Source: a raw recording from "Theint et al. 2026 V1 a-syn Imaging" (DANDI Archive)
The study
Thy1-jRGECO1a mice were injected in primary visual cortex (V1) with either alpha-synuclein pre-formed fibrils, which seed aggregates like those in Lewy body dementias, or a control solution, and imaged awake through a cranial window over the following months.

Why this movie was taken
It is one of many recordings of spontaneous or visually evoked activity. Mouse 1028, awake and head-fixed, 6 months after injection; the file does not say which injection it got. Two-photon imaging of upper-layer V1. jRGECO1a brightens in neurons and their processes when they fire; it does not report aggregates. Left: fluorescence, fixed contrast. Right: same field, dF/F against each pixel's 30th percentile in the clip, 0% black to +72% white; faint flickering grain is photon noise. Pixels 1.1 µm. Excerpt of 59.6 s, 150 frames, 0.4 s apart, each averaging 4 raw frames taken at 10 Hz, so fast events are blurred. Frames were rigidly aligned; motion in depth remains and bleaching is uncorrected. By protocol, gratings in one of 8 directions were shown to the opposite eye for 1 s, with 3 s of gray screen between; onset times and directions are not in the file. The view may be rotated or mirrored.

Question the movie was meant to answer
Which neurons are active while the mouse views gratings, when and how strongly, as data for asking whether cortical alpha-synuclein pathology affects visually evoked activity?

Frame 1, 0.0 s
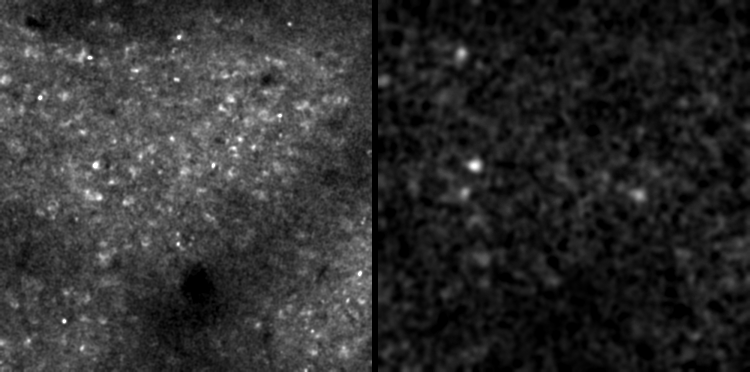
Excitatory neurons in upper-layer V1, mostly pyramidal cells given the Thy1 promoter, carry jRGECO1a, which brightens when spikes open voltage-gated channels and calcium enters the cell. In healthy mouse V1, thalamic and local recurrent inputs drive these cells and inhibitory interneurons keep firing sparse; each neuron typically prefers certain grating orientations or directions, so successive gratings should recruit different subsets. Calcium outlasts the spikes, but not by long: in Thy1-jRGECO1a lines the signal halves about 0.11–0.18 s after grating-driven firing (PMC6181368), so most of a response should fade within half a second. The study asks whether seeded alpha-synuclein aggregates, which could disturb synapses and excitability, change this recruitment; this mouse's injection is unknown, so its activity alone cannot reveal pathology.

At this moment only about four sites stand clearly above their own baseline: a strong one, a weaker neighbour tens of micrometres away, one farther off on the same side, and the moderate one in the close-up. The tissue between them is slightly raised, by about 6%, so fine processes are probably a little active too. The compact, roughly soma-sized signals suggest individual cells, though a thick dendrite cut across is possible. Many small bright points in the fluorescence view show no matching dF/F rise; they probably hold indicator trapped in lysosomes, which is known in these mice (PMC6181368), or autofluorescence. The dark hollow is probably a blood vessel, which lacks indicator. Whether a grating or spontaneous activity drove these cells cannot be told.

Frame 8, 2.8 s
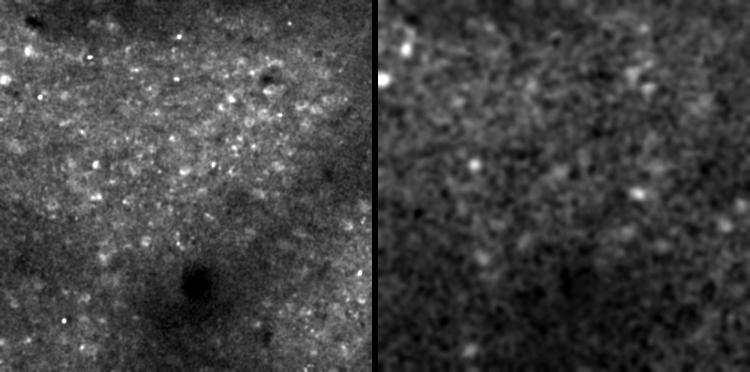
The network falls quiet, then re-engages in steps: single structures first, then a broader population. The sites active at the start fade almost to baseline by 0.8 s, as expected when spiking stops and calcium is cleared. At 1.6 s one small site beyond the vessel brightens alone for a single sample; it is narrower than the other responses, so it may be a dendrite cut across rather than a soma. The strongest cell of 0.0 s then fires again, saturating the dF/F scale at 2.0 and 2.4 s and declining by 2.8 s. As it declines, two other probable cells near the field's edge become bright, and the distant site active at the start returns.

A diffuse rise of about 15% now spreads between the cells, weakest around the vessel. It probably sums calcium in many fine dendrites and axons as shared input arrives. Steady bright points keep nearly the same brightness through the rise, so brain movement in depth is unlikely to explain most of it. A grating, or an arousal- or locomotion-linked event, could cause this; the early cell argues against a single synchronous trigger.

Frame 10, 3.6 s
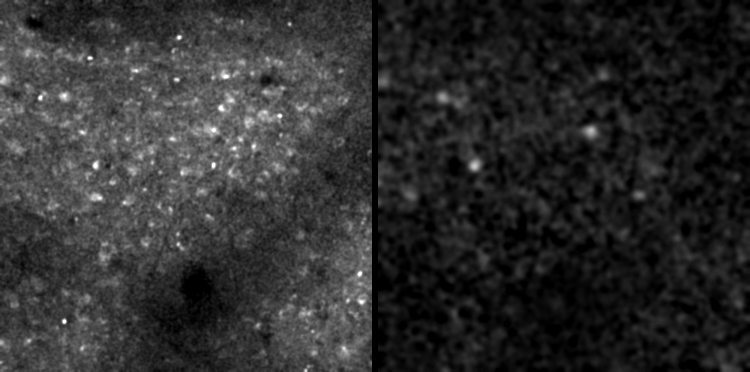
The population event ends quickly, with different neurons taking turns within it. The two edge cells bright at 2.8 s lose about half of their signal above the tissue by 3.2 s and fade further by 3.6 s. Meanwhile another probable cell and its weaker neighbour switch on, two already active cells brighten again, probably from renewed spiking, and one near the opposite edge lights up. By 3.6 s most of these have dimmed; the cell that fired alone at 2.0–2.4 s still holds a clear signal, and a new site reaches a similar level. Such staggered recruitment fits sparse firing under inhibition, with each cell spiking briefly on shared input.

The diffuse signal falls from about 14% to 6% between 3.2 and 3.6 s, probably because fine processes lost their common drive. A drop this fast fits clearance in Thy1-jRGECO1a mice, where the signal can halve in under 0.2 s (PMC6181368), and steady bright points stay unchanged, so no focus shift is needed. Some cells now appear as rings around a dim centre, as expected when the indicator stays out of the nucleus, which supports reading these as somata. Rise and fall within a few seconds could suit a grating response, but without onset times a spontaneous event fits equally well.

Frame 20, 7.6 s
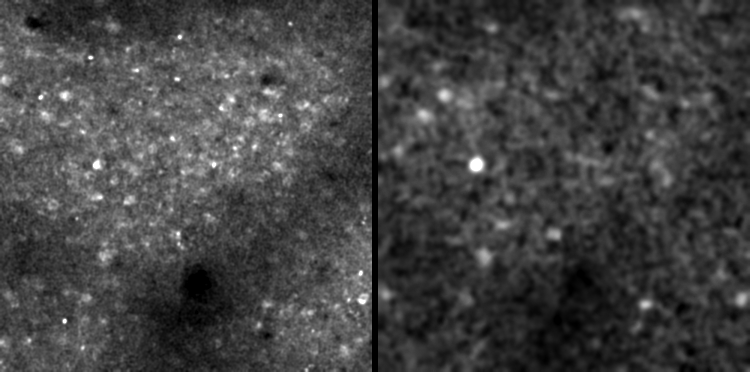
The network goes almost silent, then re-engages in two bursts led by different neurons. From 3.6 to 5.6 s the cells and the tissue between them sink to or below baseline, so spiking probably became very sparse and earlier calcium was cleared. One edge cell rises at 6.0 s, and by 6.4 s it and a probable cell at the opposite edge saturate dF/F, with several weaker ones. The first falls by about half at 6.8 s but rises again at 7.2 s, probably from renewed spiking; the other is still saturated at 6.8 s and then weakens.

A second burst begins at 7.2 s with a new cell in the lead and a diffuse rise of about 15%, again weakest around the vessel. By 7.6 s the neuron that fired alone at 2.0–2.4 s saturates and the cell that joined it at 3.2 s returns, while the site new at 3.6 s does not, so the active ensemble overlaps only partly. This onset comes about 4.4 s after that at 2.8 s, close to the grating cycle, but two repeats cannot establish visual drive. Steady bright points keep their brightness as the tissue rises, which favours calcium in fine processes over depth motion.

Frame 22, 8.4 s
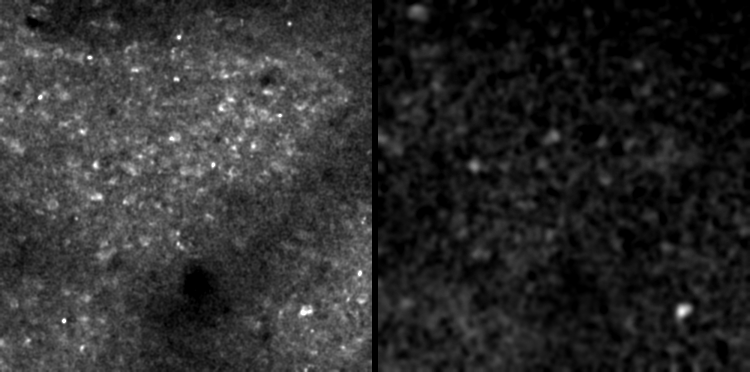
The second burst shuts down within about 0.8 s, and its leading neuron outlasts the rest. That cell still gives a strong signal at 8.0 s and is only weakly raised by 8.4 s, a graded decline that fits calcium clearance once spiking slows. Of the two weaker cells nearby, one is nearly gone by 8.0 s and the other has dimmed. Meanwhile a cell at the field's edge, faint at 7.6 s, brightens strongly and then fades.

The diffuse signal falls at each step, probably because shared drive to fine dendrites and axons ends. Against this quieter tissue at 8.4 s, a probable cell beyond the vessel becomes strongly active and another at the far corner rises moderately, so individual neurons can fire without a broad population rise. Several bright points and rings change sharpness at 8.4 s, so depth motion may exaggerate the collapse and the briefest signals. Still, different cells rise while others fall, which motion alone would not easily explain.

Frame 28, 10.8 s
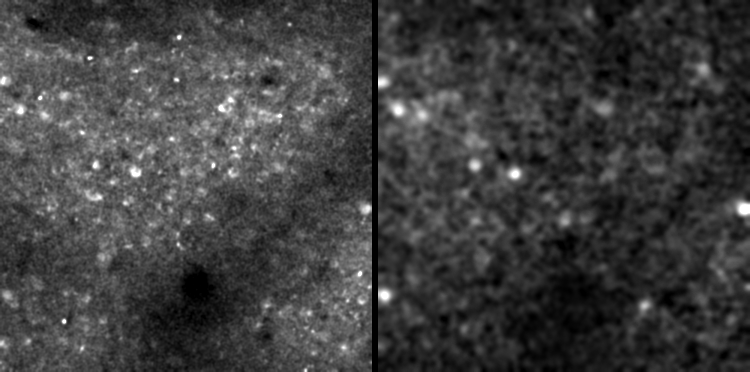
The network drops back to near-silence, then recruits a new ensemble at 10.8 s. At least five probable cells become strong together, two of them in a cluster at one edge, while a diffuse rise of about 13%, weakest around the vessel, suggests shared input to fine processes. One member, still moderate, is the neuron that led the 7.6 s burst. The cell beyond the vessel that was strong at 8.4 s stays silent while a different cell about 40 µm from it responds, so the ensemble has changed. The onset comes about 3.6 s after that of the previous burst at 7.2 s, compatible with the grating cycle but not proof of visual drive.

The quiet period is broken by brief activity. An edge cell is strong at 10.0 s, falls to about a quarter of that at 10.4 s, then saturates at 10.8 s, and the cell beyond the vessel vanished within 0.4 s after 8.4 s. Signals this brief fit short bursts of spikes, because jRGECO1a in Thy1 mice can halve in under 0.2 s (PMC6181368). Steady bright points hardly change between these samples, so a focus shift is not needed to explain them.

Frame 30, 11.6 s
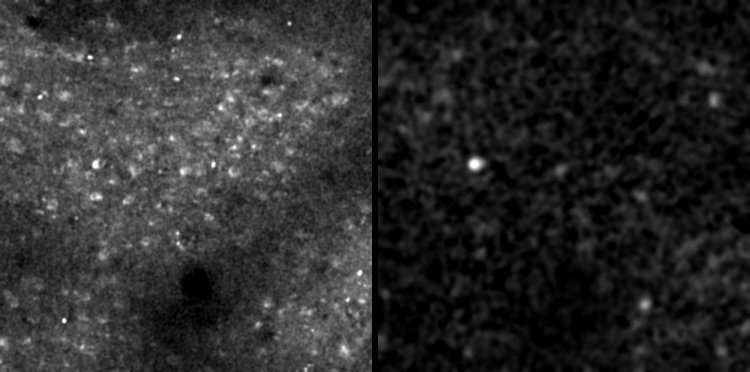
The population event winds down by 11.6 s, leaving one neuron strongly active while most of its partners fall quiet. This is the same cell that fired alone at 2.0–2.4 s and led the burst at 7.6 s. It was only moderate at 10.8 s, then saturates dF/F at 11.2 and 11.6 s, so it probably kept spiking or fired a later burst. Repeated recruitment suggests a more excitable or broadly tuned neuron, but the gratings' directions are unknown. The responding cell beyond the vessel peaks at 11.2 s and is weaker by 11.6 s, as expected when spiking slows and calcium is cleared. In the edge cluster, one cell dims while its neighbour stays bright for one more sample. Peaks therefore remain staggered within the ensemble.

The diffuse signal holds at 11.2 s and then falls from about 13% to 5% within 0.4 s, probably as shared drive to fine processes ends. One saturated cell about 45 µm from the persistent neuron loses most of its signal between 10.8 and 11.2 s, which a single brief burst would produce given the indicator's fast decay in Thy1 mice. Sustained firing fits a grating response or spontaneous activity.

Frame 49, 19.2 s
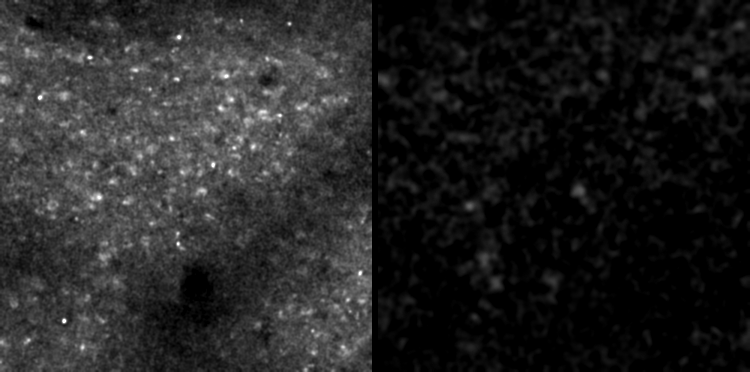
The network shifts from one persistent neuron to another, quietens, then recruits two separate ensembles. The cell saturated at 11.6 s is still bright at 12.0 s and nearly dark at 12.4 s, a drop that rapid calcium clearance can explain. A probable neuron about 50 µm away saturates alone at 12.8 s and is gone by 14.0 s, when only two weak neighbours in the cell-rich region stand out.

At 14.4 s one of these neighbours and a cell near the field's edge become clearly active. The other neighbour rises at 15.2 s along with at least three more cells, while tissue signal is only modestly raised, so recruitment is again staggered. That ensemble has mostly faded by 16.8 s. At 18.4 s a second group forms across the middle of the field; one of its neurons saturates at 18.8 s while several partners hold moderate signals, and all but weak remnants are gone by 19.2 s.

The onsets at 14.4 and 18.4 s follow the 10.8 s event by 3.6 and then 4.0 s, each with a largely different ensemble. Successive grating directions would produce this pattern, and it is becoming harder to dismiss as chance, but without onset times spontaneous activity is not excluded.

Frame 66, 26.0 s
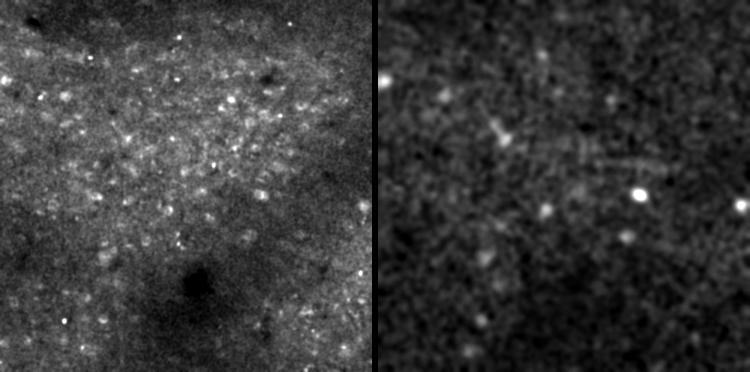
The network passes through a small, staggered event, falls nearly silent, then recruits a broad ensemble. At 20.0 s one probable neuron brightens as tissue signal rises by about 10%; by 20.4 s it has faded and another near the field's edge fires strongly. That cell is dark by 21.2 s, when the neuron that saturated at 18.8 s becomes moderate again. From 22.0 to 24.4 s activity is almost absent, broken only by single moderate cells at 22.0 and 23.2 s.

Recruitment then builds over three samples: weak sites at 25.2 s, two strong cells at 25.6 s, and by 26.0 s three probable neurons saturate, several others respond moderately, and signal rises across the tissue. One active site continues into a thin process, probably a dendrite carrying calcium from back-propagating spikes or local synaptic input. The graded build-up favours progressive spiking over an abrupt change of focus, though a small focus change could add to the last step.

The interval from 18.4 to 26.0 s is close to two 4 s cycles with little response between, as could happen if one grating suited few cells here. The 20.0 s event does not fit that cycle, so some activity is probably spontaneous.

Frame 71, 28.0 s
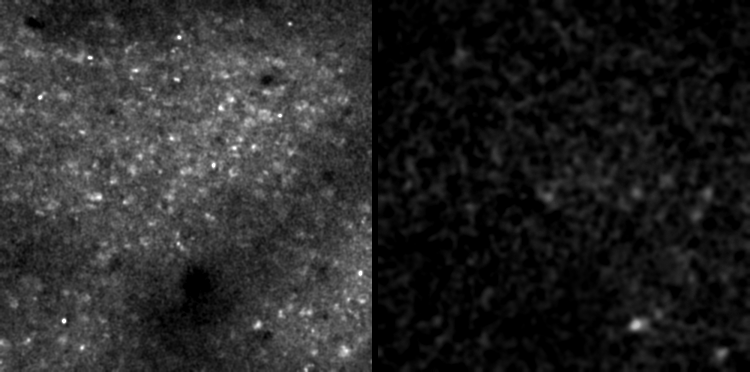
The population event of 26.0 s winds down over about 1.6 s, with its neurons falling silent at different times. The brightest central cell fades in steps until 27.6 s. This decay is slower than the indicator's own in Thy1 mice, which halves in under 0.2 s (PMC6181368), so the cell probably kept spiking at a falling rate. One edge cell stays saturated at 26.4 s before dimming. Meanwhile a probable neuron near it, only moderate at 26.0 s, becomes the strongest at 27.2 s, probably from later spiking, so its peak is again staggered; it then loses most of its signal by 27.6 s, as expected after one short burst.

The thin process fades by 26.4 s while its attached site persists, as expected because small dendrites can clear calcium quickly. The diffuse signal drops from about 11% to 2% at 26.4 s and recovers to 8% at 26.8 s. Steady bright points keep their brightness through this dip, so it probably reflects two waves of input to fine processes more than movement in depth.

By 28.0 s the earlier ensemble is nearly silent and a probable cell beyond the vessel fires.

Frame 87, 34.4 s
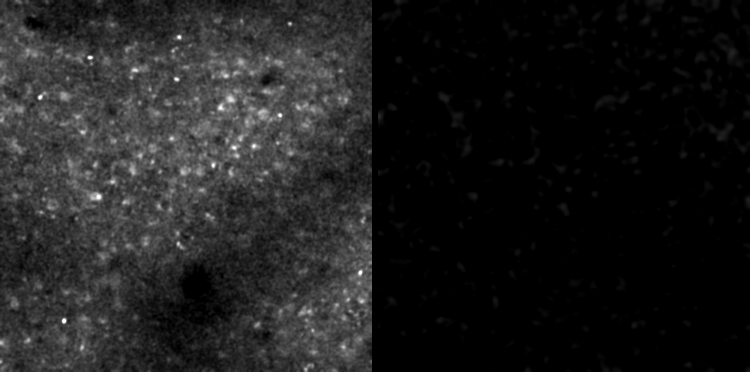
The network recruits a chain of largely different neurons, then falls almost silent. The cell beyond the vessel is already dark by 28.4 s, as expected after a brief burst, leaving weak sites until 29.6 s. Probable neurons at opposite edges then rise together and peak at 30.0 s, joined by a cell in the cell-rich region and others beyond the vessel. The cell-rich neuron saturates at 30.4 s with a short process beside it, while a cell near the field's edge becomes almost as strong and tissue signal peaks at about 10%, probably calcium in fine processes under shared input. Leadership keeps moving: a central cell dominates at 31.2 s, one beside the vessel saturates at 31.6 s, and another nearby is strong at 32.0 s. This succession, with each cell bright for only one or two samples, suggests brief bursts rather than one synchronous response.

By 32.8 s almost nothing exceeds baseline. At 33.6 s one neuron beyond the vessel, the same that fired at 8.4 s, responds strongly on its own and is gone by 34.0 s, so the silence is not complete. At 34.4 s no site stands out.

The 30.0 s event follows that at 26.0 s by 4.0 s, as the grating cycle predicts, but visual drive remains unproven.

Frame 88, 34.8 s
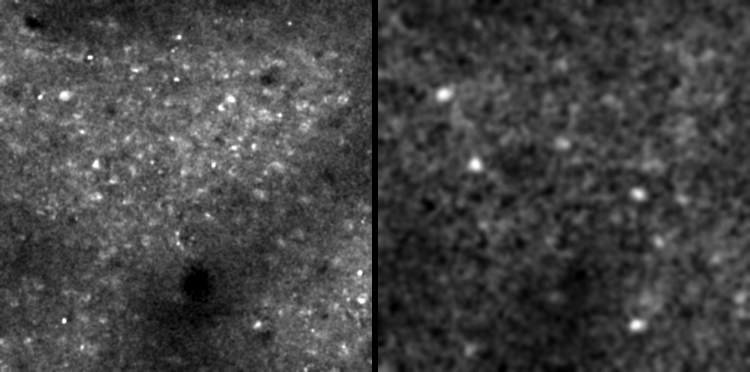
The network snaps out of near-silence within 0.4 s: four widely separated probable neurons become strongly active together, two near one edge, one in the cell-rich region and one beyond the vessel, with several weaker partners. The first three also fired together at 3.2 s, so they may share input or similar tuning. Calcium enters during spiking much faster than it is cleared, so jRGECO1a can rise this abruptly. The strong sites are compact and stand well above their surroundings, so firing is the likelier explanation for them. Their wide scatter suits input shared across the field, with inhibition probably keeping most cells quiet.

The tissue between cells also swings from below baseline to about 16% above it, least around the vessel, probably from calcium in many fine processes. Steady bright points change only a few per cent while the whole field gains over 20%, so depth motion could account for little of the swing.

The onset comes 4.4–4.8 s after the event at 30.0–30.4 s, slightly long for a strict 4 s cycle, though response latency can vary, so visual drive remains unproven.

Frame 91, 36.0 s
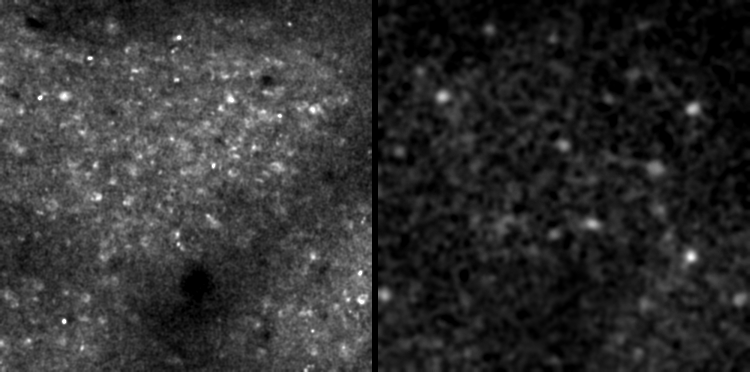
The population event of 34.8 s winds down while participation passes from cell to cell. Of its four strong sites, only the one beyond the vessel is still near saturation at 35.2 s, when two others peak in and near the cell-rich region; the remaining three fall by a third to a half. Both new cells dim at 35.6 s as new sites light up toward the field's edge. By 36.0 s at least three more probable neurons stand out across the field, including another beyond the vessel. The signal between cells falls step by step, from about 16% to 6%, so late cells light up as summed calcium in fine processes probably declines.

One edge cell dips at 35.2 s, saturates dF/F again at 35.6 s, then weakens. Because the indicator can halve in under 0.2 s in Thy1 mice (PMC6181368), two short bursts would produce this. The gradual fall of the other 34.8 s cells likewise supports real firing at that onset rather than a momentary change of focus. Whether a grating drove the sequence remains unknown.

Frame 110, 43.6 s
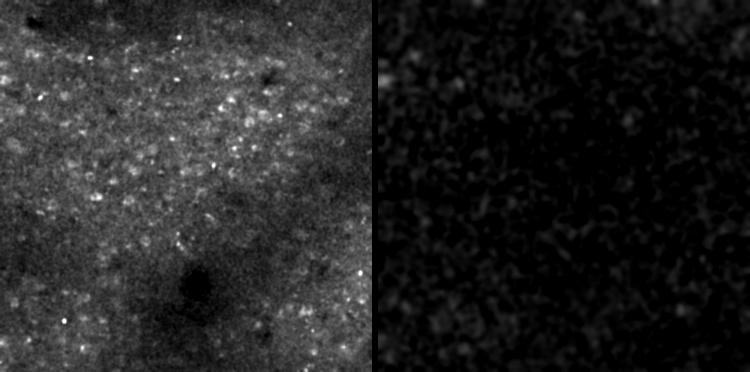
The network shifts from population events to sparse firing by one or two cells at a time. The 36.0 s ensemble is almost gone by 36.4 s, as fast indicator decay allows. At 38.0 s a probable neuron near the field's edge saturates dF/F, with two moderate partners and tissue raised by about 8%; by 38.4 s it has dimmed and another edge neuron, which had fired at 35.6–36.0 s, takes the lead. A cell in the cell-rich region stays moderate until 39.6 s, so it probably kept spiking after the others stopped.

At 40.0 s a probable cell beside the vessel saturates and another responds moderately while the surrounding tissue stays dark, so strong somatic firing does not require a broad rise. As these fade, two cells beyond the vessel become strong at 40.4 and 40.8 s, again with little tissue signal, and both are gone by 41.2 s, as expected after brief firing.

A faint, scattered rise at 42.4 s recruits no strong cell, and almost none exceeds baseline by 43.6 s. The 38.0 s event falls about 3 s after the last population onset, but nothing comparable follows near 42 s. A grating could have been shown then without recruiting this field strongly.

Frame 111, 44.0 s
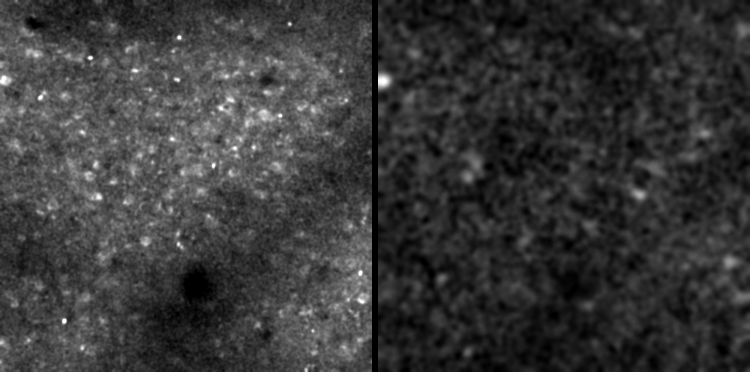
The network begins to re-engage after near-silence, led by one probable neuron at the field's edge. This site was already weakly raised at 43.6 s and becomes strongly active within 0.4 s, probably because renewed spiking lets calcium in faster than it can be cleared. The other responses are only moderate: a small pair of neighbouring sites, one compact site in the cell-rich region, and weaker ones toward the opposite edge. Recruitment is therefore uneven, as expected if shared input drives a few cells strongly while inhibition or mismatched tuning keeps most near baseline.

The tissue between cells also rises from about 1% to 10% above baseline, least around the vessel. Calcium in fine processes probably causes most of this, because steady bright points keep their brightness while the field gains about 11%; a small change of focus in some rings cannot be excluded. The edge cell's rise far exceeds its surroundings, making firing the likeliest explanation there. A grating or spontaneous activity could be the cause.

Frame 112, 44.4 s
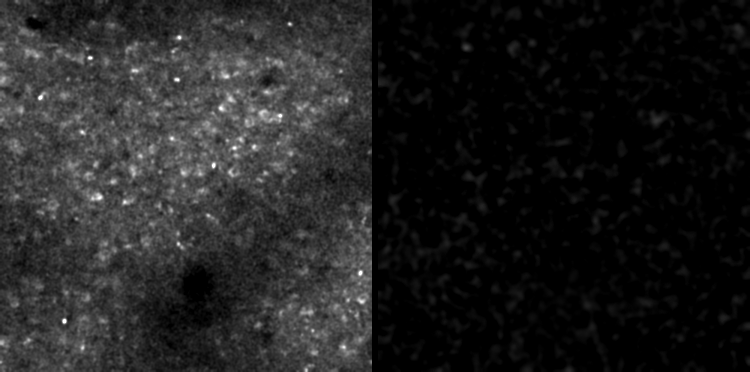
The network's re-engagement at 44.0 s collapses within 0.4 s, and no neuron now stands clearly above baseline. The edge cell, the small pair, the compact site in the cell-rich region and the weaker sites all disappear together, and the tissue between them falls mostly below baseline. The likeliest reading is that one short volley of input ended and spiking stopped. In Thy1-jRGECO1a lines the signal halves in about 0.11–0.18 s (PMC6181368), so 0.4 s leaves roughly a tenth to a fifth of it, close to the small remnant measured at the edge cell.

A shift in imaging depth is a weaker alternative. The small bright points, which should be sensitive to focus, lose only about 4% while the whole field loses 12%, although they vary slightly more than usual at this step. Spiking too sparse to lift a cell above baseline could continue unseen. Nothing here shows whether a grating was presented.

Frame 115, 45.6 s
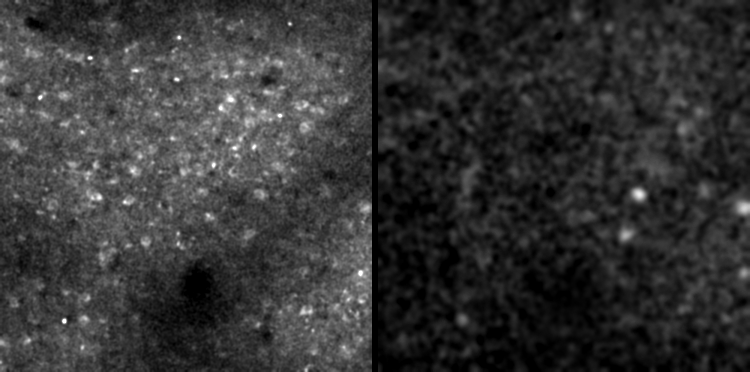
The network re-engages in two small, local steps, with different neurons leading each. After staying almost silent through 44.8 s, three neighbouring sites to one side of the vessel light up at 45.2 s, one strongly. By 45.6 s that site is only weakly raised and its partners have nearly vanished, as expected after a brief burst given the indicator's fast decay in Thy1 mice. Meanwhile two probable neurons between the cell-rich region and the vessel, and another at the field's edge, become strong, with weaker sites around them. The same three were active together at 25.6–26.0 s, so they may share input or similar tuning. Their compact, soma-sized signals stand well above the surroundings, as expected when spiking admits calcium quickly. The succession again suggests staggered recruitment.

The tissue between cells rises over both steps, to about 8%, least around the vessel, probably from calcium in fine processes. Several round somata become clearer in fluorescence as they brighten, while steady bright points do not change, so depth motion probably contributes little. A grating or spontaneous activity could be responsible.

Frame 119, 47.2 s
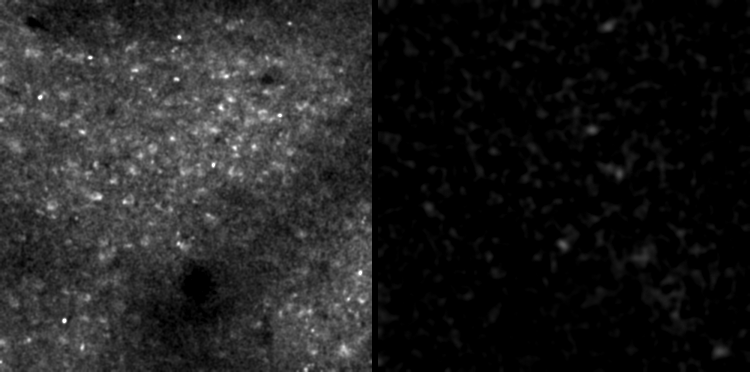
The ensemble of 45.6 s winds down as brief activity passes to other neurons, and then the field goes nearly dark. The two central cells dim at 46.0 s; by 46.4 s the stronger keeps only a weak signal and the other has almost merged with its surroundings, slower than the indicator's own decay and so probably sustained by some remaining spikes. The edge cell, by contrast, loses most of its signal by 46.0 s, as after a single burst. Near the opposite edge one structure switches on at 46.0 s, and at 46.4 s another only about 12 µm from it is the brighter, so two neighbouring cells, or a cell and its process, probably fire in turn. At 46.8 s the neuron that has been recruited repeatedly since the start responds moderately. Recruitment is again staggered.

The tissue signal rises again at 46.4 s, to about 11%, most clearly in the region beyond the vessel, probably from calcium in local processes. By 47.2 s most tissue lies below baseline and the 46.8 s cell has vanished. Both drops are within reach of calcium clearance in Thy1 mice (PMC6181368), and steady bright points stay unchanged, so firing has probably become very sparse.

